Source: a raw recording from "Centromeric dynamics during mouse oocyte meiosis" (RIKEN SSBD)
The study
The collection holds confocal time-lapses on SUMO, PIAS ligases, Sgo2 and PP2A at centromeres, and on centromeric cohesion, in mouse oocytes during meiosis.

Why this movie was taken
It is one of several recordings of oocytes expressing mEGFP-PIAS1(dn), the dominant-negative C350S form of this SUMO ligase; the collection also has oocytes expressing mEGFP-PIAS1. It was not picked for what it shows and may be uneventful. Left panel: fluorescence, a maximum projection of 10 planes 2.7 µm apart, with the fusion in green and H2B-mCherry (chromosomes) in magenta. Right panel: transmitted light, middle plane only. 0.094 µm per pixel, field 30 µm. 105 frames, about 9.46 min apart, 0 to 983.3 min; the meiotic stage at time 0 is not recorded, and no treatment time is given. One frame is missing and black. Jumps of the whole field are probably the microscope re-centring. Images are smoothed, gamma 0.8, with one fixed contrast per channel, so a weak channel can be mostly background; bleaching is uncorrected. The projection loses depth.

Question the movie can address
Where is the mEGFP-PIAS1(dn) signal relative to the chromosomes, and how do the signal, the chromosomes and the cell change, if at all, over the recording?

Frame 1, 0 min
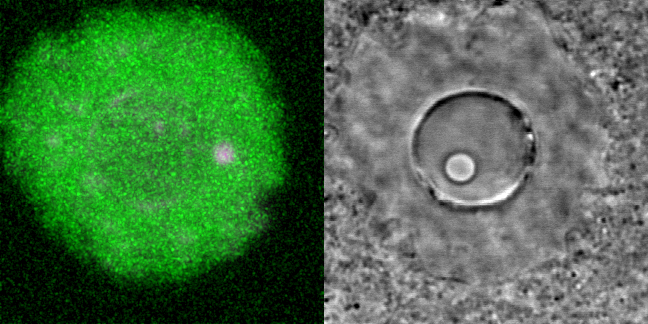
This is a fully grown mouse oocyte still arrested in prophase I, with its germinal vesicle (nucleus) intact. The field lies inside the much larger cell: granular cytoplasm surrounds a smoother nucleus about 25 µm across. The sharply outlined 11 µm sphere within it is best read as the nucleolus, with a probable vacuole inside, since a germinal vesicle would be about twice that size.

At resumption, CDK1 activity normally breaks down the envelope, chromosomes condense, and a spindle aligns the bivalents before anaphase I and polar body extrusion. Sgo2 with PP2A protects centromeric cohesin, so sister chromatids stay paired until meiosis II. PIAS1 is a SUMO E3 ligase; the C350S form should lack ligase activity and compete with the endogenous enzyme, testing whether SUMOylation matters for these steps.

Now mEGFP-PIAS1(dn) fills the nucleoplasm, leaving the cytoplasm nearly dark, as expected if it is imported and retained behind a closed envelope. It is dimmer over the nucleolus, probably excluded there, with nucleoplasm above and below filling in the projection. H2B-mCherry is faint, tracing partial arcs at the nucleolar rim and one compact focus beside it, probably clustered heterochromatin. The fusion may also be present at that focus, but individual centromeres cannot be identified.

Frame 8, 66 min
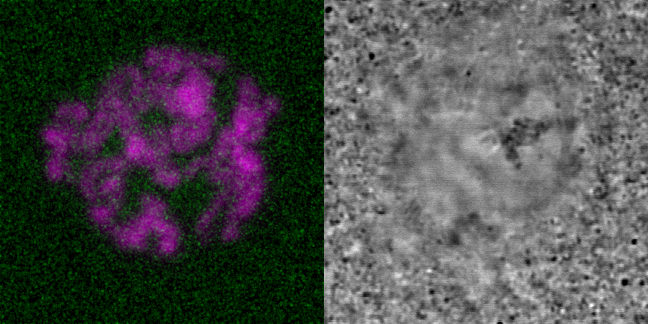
The oocyte has resumed meiosis and broken down its germinal vesicle. The nucleus stays closed through 57 min, while H2B-mCherry patches strengthen and spread from about 47 min, so condensation probably begins before the envelope opens. Within the next 9 min the nucleolus disperses, and the fusion falls to a dim background, only slightly brighter over the former nuclear space. No smooth nuclear outline is visible in the middle plane, but one plane cannot show whether all envelope membrane has gone.

That drop fits release rather than destruction: mEGFP-PIAS1(dn) escaping a 25 µm nucleus into an oocyte roughly 80 µm wide would be diluted about thirtyfold. Rising CDK1 activity probably drives this by dismantling pores and lamina and dispersing the nucleolus. The chromosomes are now thick, crowded masses in a rough shell around the former nuclear space, with no visible alignment. The fusion shows no clear enrichment on them, although a weak centromeric pool could be hidden at this contrast.

PIAS1(dn) therefore did not prevent breakdown in this oocyte; whether it delayed it cannot be judged without a control.

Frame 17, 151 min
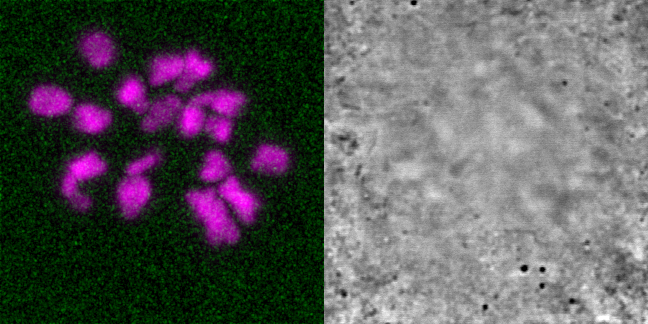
The oocyte has moved into early prometaphase I: its chromosomes have shortened and separated into discrete bodies, but they have not congressed. The crowded H2B-mCherry masses resolve mostly between 76 and 95 min, probably through condensin-driven compaction. They end as about 16 countable bodies, fewer than the 20 expected bivalents, probably because some overlap in projection. Bent and two-lobed shapes fit homologues held by chiasmata.

The chromosome group first tightens to about 19 µm, then spreads to about 24 µm by 151 min as neighbours separate. Growing microtubules may push them apart, but no spindle marker tests this.

A wrinkled, 21 µm boundary is clear at 95 min, breaks up through 132 min and is gone by 151 min. The envelope probably became leaky first, releasing the fusion by 66 min, while membrane remnants persisted around the chromosomes.

mEGFP-PIAS1(dn) stays diffuse, with no detectable chromosomal enrichment, and has not blocked condensation here.

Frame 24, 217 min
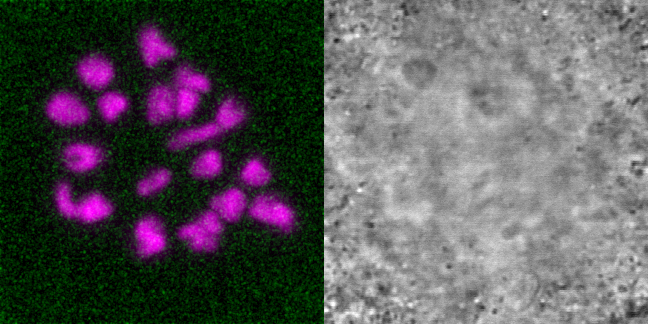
The oocyte remains in early prometaphase I: its bivalents keep moving past one another, but no metaphase plate forms. The chromosome group stays about 22–24 µm across, so the earlier spreading has levelled off. One small body shifts roughly 4–5 µm relative to a neighbour as it joins the periphery, while the long, curved bivalent straightens and shifts. Microtubules and motors, perhaps with actin flow, probably drive these movements. At least 16 bodies are distinguishable, and one has a dim centre, suggesting a ring bivalent joined by two chiasmata.

A short chromosome stays near the centre and is visible in the middle plane early on, so not every bivalent lies in a peripheral shell. The surrounding cytoplasm remains poor in granules, but no spindle is resolvable.

mEGFP-PIAS1(dn) stays diffuse, without visible chromosomal enrichment. About 2.5 h after breakdown, unaligned chromosomes do not establish a defect: in normal mouse oocytes, alignment also takes hours.

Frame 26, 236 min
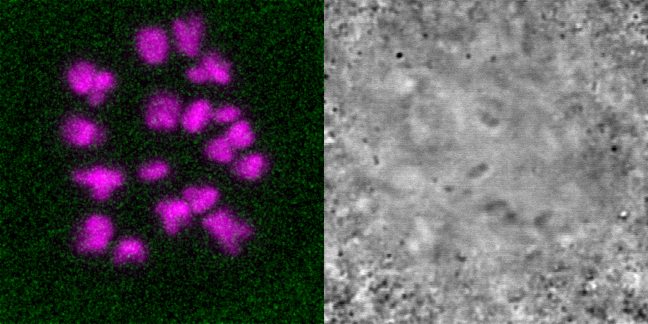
The oocyte is still in prometaphase I, and its chromosome group turns largely as a unit rather than aligning. Between 227 and 236 min the peripheral bivalents all shift clockwise by roughly 15° around a nearly stationary centre, and the short central bivalent tilts the same way. This turn probably explains much of the group's narrowing, to about 20 by 24 µm, so it should not be read as plate formation. A young microtubule mass may be rotating, or cytoplasmic flow may be carrying the group, but the whole oocyte could also have rolled; this small field cannot separate these.

Some local rearrangement accompanies the turn: two neighbours come together at the edge, and a curved body, which may be one bivalent or two overlapping ones, becomes three-lobed. A cross-shaped body at 227 min fits homologues held by a single chiasma. About 18–19 bodies are now distinguishable, close to the expected 20, with no evidence of homologue separation. mEGFP-PIAS1(dn) stays diffuse, without visible chromosomal enrichment.

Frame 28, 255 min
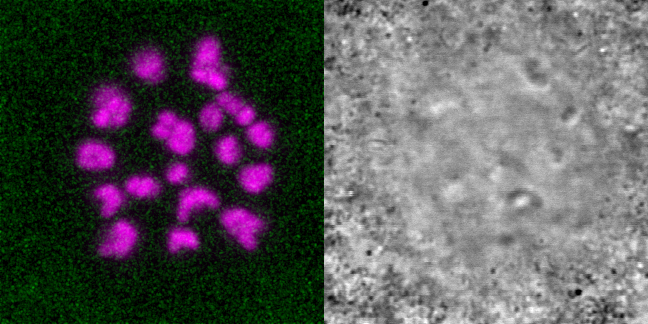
The oocyte remains in prometaphase I: its bivalents are still rearranging within a slightly tighter, rounder group, about 18–19 by 21 µm, and no edge-on plate is visible. Little moves as a whole until 246 min. The outer bivalents then appear to swing back roughly 10° counterclockwise, although some identities are uncertain. A partial reversal fits oscillating forces or small rolls of the cell better than sustained rotation in one direction.

Local movements also continue. Two bivalents at the lower interior part, and one shifts to the periphery while the other opens into an arch. The three-lobed body lengthens, then resolves into a bent and an oval body, so two bivalents probably overlapped there. Separation of homologues is less likely, since about 18–20 bodies remain, consistent with 20 intact bivalents. Microtubule motors probably drive this sorting within the granule-poor zone.

mEGFP-PIAS1(dn) stays diffuse, without visible chromosomal enrichment.

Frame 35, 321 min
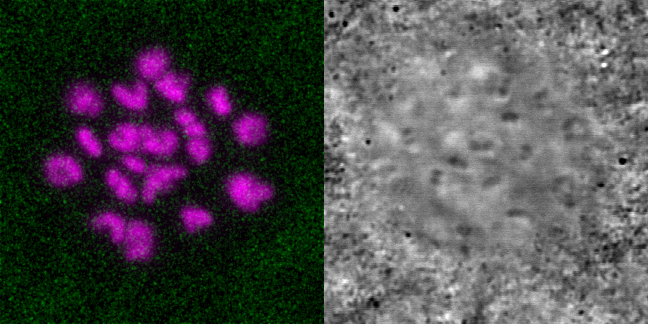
The oocyte stays before anaphase I, with bivalents continuing to rearrange in a round group and no edge-on plate in view. A row of bivalents gathers along one edge by 265–274 min, then breaks up by 303 min. One two-lobed member moves about 2–3 µm inward, and two large interior bodies come side by side. Across 255–312 min the group also drifts counterclockwise, by only a few degrees per frame. It changes from about 18.5 by 21 µm to 21 by 20 µm, so its earlier tightening was temporary.

About 19 bodies separate clearly from 303 min, matching 20 intact bivalents with one overlap. By 312–321 min several interior bodies are elongated with a similar tilt, perhaps as microtubules begin pulling homologues toward opposite poles, but others point elsewhere.

More bivalents now appear as dark spots in the transmitted-light middle plane. The group may be flattening in depth, although a focus change or cell roll would look the same. A plate seen face-on would also look like a round scatter of separate bivalents, so neither alignment nor a delay can be judged from this view.

mEGFP-PIAS1(dn) remains diffuse, without visible chromosomal enrichment.

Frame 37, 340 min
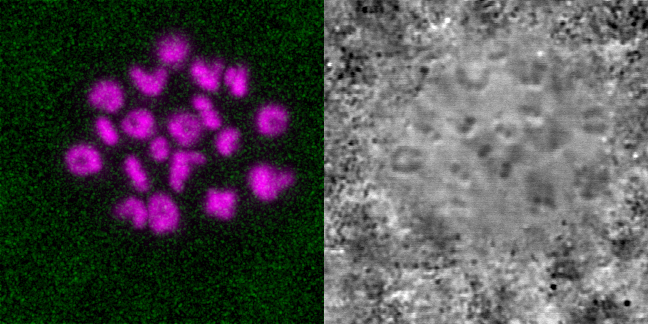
The oocyte stays before anaphase I, and its bivalents spread apart locally within a round group. Two large interior bivalents that touched at 321 min move from about 2.8 to 4.4 µm apart, centre to centre. A lower peripheral body changes from a wedge to two-lobed, then to a squarish four-cornered outline, so it may be one tumbling bivalent or two overlapping ones. The group hardly changes in extent, about 21 by 19 µm.

This spacing makes shapes clearer: several rounded bodies have dim centres, and one at the left edge is also hollow in transmitted light, supporting a ring bivalent with two chiasmata. About 19–20 bodies remain, with no homologue separation. The small central body becomes rounder, probably tilting end-on, so the shared tilt seen earlier does not spread to all bivalents.

Many bivalents still lie in the middle plane. A flattened array viewed face-on could look like this, so lack of a visible edge-on plate does not prove misalignment. mEGFP-PIAS1(dn) shows no enrichment on chromosomes; its diffuse signal is weaker across the whole granule-poor chromosome zone than in the surrounding cytoplasm.

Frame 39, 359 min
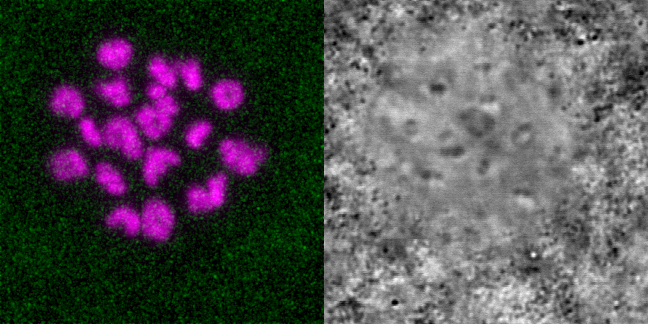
The oocyte stays before anaphase I, and its bivalent group again turns largely as a unit. It turns only about 6° clockwise by 350 min. By 359 min, widely separated peripheral bivalents have all swung roughly 18° counterclockwise, while the group's extent stays about 20 by 19 µm. Turns in both directions fit intermittent forces on a shared microtubule mass, or rolling of the oocyte, better than steady spinning. A spindle viewed along its axis would show such turns in this plane, so they do not argue against alignment.

Local sorting continues. The small central bivalent probably slips over the bent one by 350 min, then beside a ring-shaped neighbour, while a rod-shaped bivalent comes to overlap another ring. The squarish body opens into two linked lobes, more easily explained by two overlapping bivalents than by one tumbling; this would complete the expected 20. Separating homologues are possible but less likely.

In transmitted light, interior bivalents remain visible but the left-edge ring has faded, so the array may be curved or tilted rather than flat. mEGFP-PIAS1(dn) shows no chromosomal enrichment and stays weaker across the chromosome zone.

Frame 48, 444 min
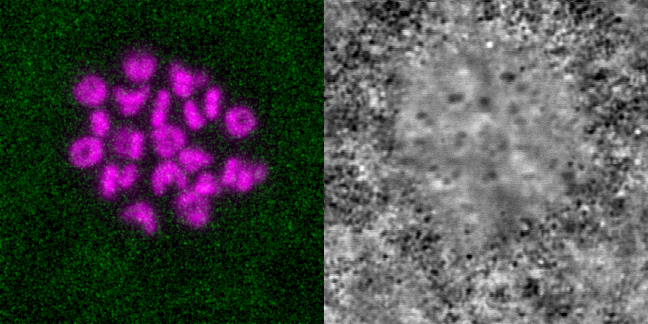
The oocyte holds 20 individually resolved bivalents that draw modestly together, in a view that fits either late prometaphase I or a metaphase plate seen face-on. The two linked lobes separate into a rod and an oval by 369 min, so they were two bivalents. From then 20 bodies can be counted, the full set, so homologues are probably still joined by chiasmata.

The group swings back about 10° clockwise by 378 min and keeps rocking in both directions by 5–10° per step, as a spindle turning about its own axis or a rolling cell would. It tightens from about 20 by 19 to 18.5 by 17.5 µm. Interior ovals lengthen or line up beside neighbours, and the lower bivalents crowd together.

Several bivalents stay open rings. This does not show weak tension: in another oocyte of this collection, an edge-on plate turned to face the viewer and its bivalents then looked like the same scatter of ovals and rings. The round granule-poor zone, without visible fibres, also fits a spindle seen end-on. mEGFP-PIAS1(dn) is not enriched on the bivalents and stays weaker over this zone than in the surrounding cytoplasm, where its signal is slowly rising.

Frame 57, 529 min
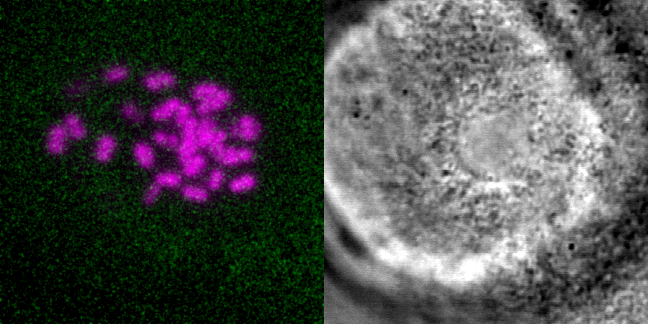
The oocyte enters anaphase I between 511 and 520 min, separating its homologues about 7.6 h after envelope breakdown. Until 511 min its bivalents draw closer, to about 17 by 16 µm, and the whole group turns counterclockwise by about 40° by 501 min, a more sustained turn than the earlier back-and-forth ones. Large rings persist around them. By 520 min the rings are gone, and at least 33 smaller, mostly two-lobed ovals fill almost the same outline, about 17.5 by 14 µm. That number approaches the 40 dyads expected from 20 bivalents, so both sets probably overlie each other, seen along the spindle axis. Separase has probably cut arm cohesin and resolved the chiasmata. By 529 min many ovals lie scattered to one side as a set moves away.

From 520 min the middle plane crosses a rounded cell margin, either the cortex or a forming polar body, so the apparatus has probably reached the surface; large refocusing contributes.

The overlaid sets support a plate viewed end-on before anaphase, not a failure to align. An oocyte with the unmutated fusion took a similar time, about 7.7 h. mEGFP-PIAS1(dn) is not enriched on chromosomes and is weaker across their zone.

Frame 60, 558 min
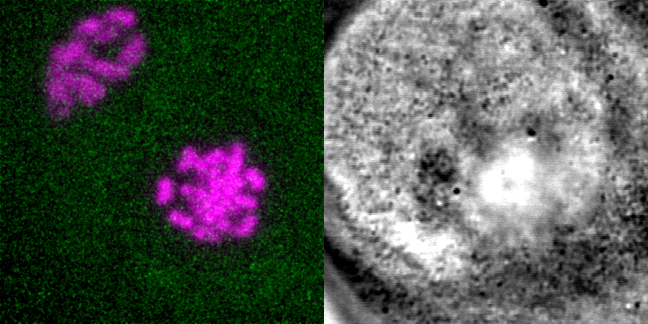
The oocyte has separated its homologues into two chromosome sets, confirming anaphase I. By 539 min, two H2B-mCherry groups lie about 16 µm apart in projection, and they remain distinct at 558 min. The scattered bodies at 529 min were probably mostly one departing set, partly outside the imaged depth. Separase has probably released arm cohesion, while spindle elongation drives the sets apart.

One set stays bright and forms a rosette, tightening from roughly 11 to 10 µm. Its roughly 18–20 ovals at 539 min fit 20 dyads, sister pairs held by Sgo2–PP2A-protected centromeric cohesin, though the sisters are not resolved. The rosette probably shows a spindle pole or a forming meiosis II array end-on. The other set is dimmer, nearly leaves view at 548 min, then returns as a crowded, elongated group. It may be in the polar body, but no furrow proves this.

mEGFP-PIAS1(dn) stays diffuse and did not prevent homologue separation here.

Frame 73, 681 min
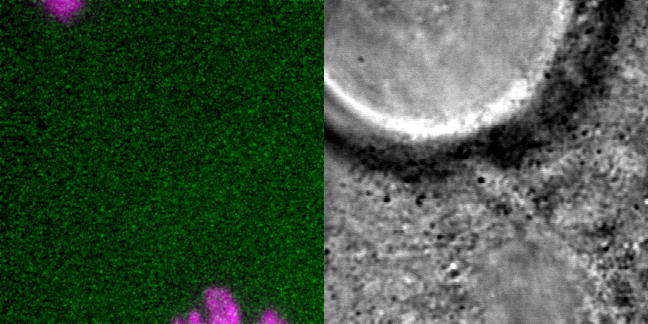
The oocyte moves straight into meiosis II: its retained chromosomes scatter, become bipolarly oriented and congress into what is probably a metaphase II plate. By 577–586 min the two sets touch in projection, with several bodies strung between them, then part again; rolling or tilting of the pair probably overlays them, though true late separation of a few chromosomes is possible. The rosette loosens and sends outliers outward by 596 min, and two bodies still lie between the sets at 615 min before joining the lower one. Some outliers open into hollow or V shapes, one with a bright apex, as expected for sister arms freed of cohesin but held at the centromere.

By 624 min most dyads are elongated along one tilted axis, and by 643–662 min they form a band of parallel rods about 13–14 µm wide, probably pulled toward opposite poles against centromeric cohesion. Not every pair is resolved, so some premature separation could be missed.

The other set clumps over a smooth, rounded compartment, bounded by a dark cleft, strongly supporting first polar body extrusion. The gap reaches about 25 µm as the plate leaves the field.

The diffuse mEGFP-PIAS1(dn) signal grows stronger, yet shows no chromosomal enrichment and no nuclear accumulation. In another oocyte, the unmutated fusion brightened on chromosomes within about an hour of anaphase I.

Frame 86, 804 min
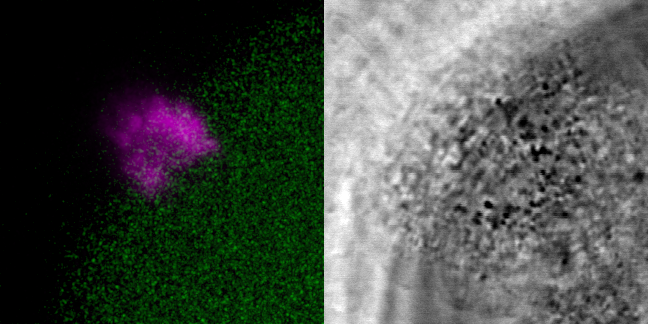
The clumped polar-body set stays quiescent after the plate leaves view: its chromatin keeps one shape, and the granules beneath it barely move. At 690 min this mass lies at the edge of the field while the plate is already gone; by 700 min the view has shifted, probably by re-centring, and the same mass sits in the middle. Its three-lobed outline is unchanged across the jump and already recognisable at 643–671 min, so it is the set that clumped over the polar body compartment, not a metaphase II array. Its stability therefore says nothing about metaphase II arrest.

The mass is about 10 µm across, blurred and at the cell margin. The prominent granules beneath it hold nearly the same places from frame to frame through 804 min, while the deeper cytoplasm keeps changing. Such stillness fits a quiescent or degenerating polar body lying over a living oocyte. H2B-mCherry fades with little change of shape, as bleaching would explain.

The dark exterior shows that the diffuse signal comes from the cell, probably mEGFP-PIAS1(dn) with some autofluorescence. Deeper in the cell it keeps strengthening despite repeated imaging, probably through continued synthesis of the fusion, and it is not enriched on the chromatin.

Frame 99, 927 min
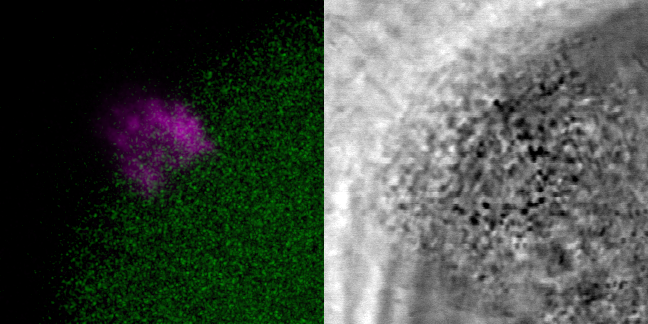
The chromatin mass stays quiescent while the cytoplasm deeper in keeps moving, which fits a dormant first polar body lying against a living oocyte. The mass holds its three-lobed shape at the cell margin. The dark granules in the roughly 15–17 µm zone it overlies keep nearly the same arrangement between frames through 927 min, drifting only slowly. Beyond that zone, darker granular patches appear, shift and disperse between frames, so organelles there are probably still being stirred by actin and microtubules. No membrane is resolved between the two zones, however, and small focus changes could add to the apparent motion.

The mass neither divides nor visibly decondenses into a nucleus. Its H2B-mCherry signal keeps fading without a change in shape, so bleaching explains this better than chromatin loss. With the meiosis II plate out of view, metaphase II arrest cannot be tested. mEGFP-PIAS1(dn) remains diffuse, without visible chromatin enrichment, and its cytoplasmic signal rises slightly further, as continued synthesis would explain.

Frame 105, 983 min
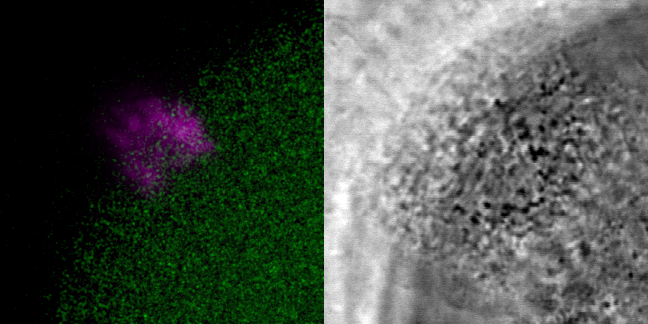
The cell stays in the same quiet state to the end of the recording, about 15 h after envelope breakdown. The chromatin mass keeps its three-lobed shape, neither dividing nor forming a nucleus, and H2B-mCherry dims only slightly, as bleaching would explain. Granules beside and beneath it hold their pattern.

Deeper in, small dark granules come and go between frames, and a diffuse patch that lasts until about 974 min gives way to a compact spot roughly 2 µm away. Because the neighbouring granules stay sharp and fixed, a large focus change is unlikely; slow cytoplasmic stirring fits better, still supporting a dormant polar body against a living oocyte.

mEGFP-PIAS1(dn) remains diffuse and not visibly enriched on chromatin. Across the movie, it was nuclear before breakdown and diffuse afterwards, and this oocyte still separated homologues and probably built a meiosis II plate. Subtle centromeric or cohesion defects, and metaphase II arrest, remain untested.

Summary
During meiosis I, the oocyte must release its chromosomes from the nucleus, orient homologue pairs on a spindle, and cut arm cohesion while centromeric cohesion keeps sisters paired. At 0 min this oocyte was in prophase I, with mEGFP-PIAS1(dn) concentrated in its nucleus. Between 57 and 66 min the nucleus opened and the fusion dispersed, probably diluted into the cytoplasm; a wrinkled boundary was still clear at 95 min and gone by 151 min. The chromosomes condensed into bivalents, which rearranged and repeatedly turned as a group. All 20 could be counted from 369 min, and the group drew together, probably as a plate seen face-on. Homologues began separating between 511 and 520 min, at first with both sets overlaid, giving two clear sets by 539 min. One set clumped, probably in the first polar body. The retained dyads scattered, some with open sister arms, then formed a probable metaphase II plate by 643–662 min. That plate left view after 681 min. From 690 to 983 min the clumped polar body set alone stayed in view, quiet beside slowly moving cytoplasm.

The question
The movie answers partly. The fusion is clearly nuclear at 0–57 min, weaker over the nucleolus and possibly present at the bright chromatin focus. From 66 min it is dim and diffuse, with no visible enrichment on bivalents, separating sets, the probable meiosis II plate or the final chromatin mass. From about 340 to 511 min it is weaker across the whole chromosome zone than in the surrounding cytoplasm. Its cytoplasmic signal rises slowly, roughly from 300 min to the end, probably through continued synthesis. In an oocyte expressing unmutated mEGFP-PIAS1, the fusion brightens on chromosomes within about an hour of anaphase I, so the lack of enrichment here may reflect the mutation, although one pair of cells and different display scaling cannot establish it. A weak centromeric pool could still be hidden. The chromosomes condense, homologues separate and the oocyte probably extrudes a polar body, so the fusion did not block these steps here. Breakdown to anaphase took about 7.6 h, against 7.7 h in that unmutated-fusion oocyte, so no delay is evident. Effects on centromeric cohesion or metaphase II arrest remain unresolved.

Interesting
1. The fusion escaped by 66 min, but a wrinkled nuclear boundary was still clear at 95 min. Pores or lamina may fail before membranes clear. Loss of confinement is certain; the boundary's identity is probable. Image membrane, lamin and pore markers together with an inert nuclear protein.

2. Bivalents turned together: about 15° one way by 236 min, 18° the other way by 359 min, then about 40° in that second direction between 444 and 501 min. If the spindle was seen end-on, it may have been turning about its own axis. The turns are clear, but the cause is not, since the oocyte may roll. Image whole oocytes with microtubule and cortical markers, then perturb microtubules or actin.

3. The two anaphase products diverged: one clumped while the other kept separate chromosomes and probably built a new plate by 662 min. Polar body cytoplasm may lack enough spindle or CDK1 activity. The clumped set can be followed by its shape into the final mass, so its long quiescence is secure; focus still differs between the sets. Test with full-depth imaging, a membrane marker and a CDK1 sensor.

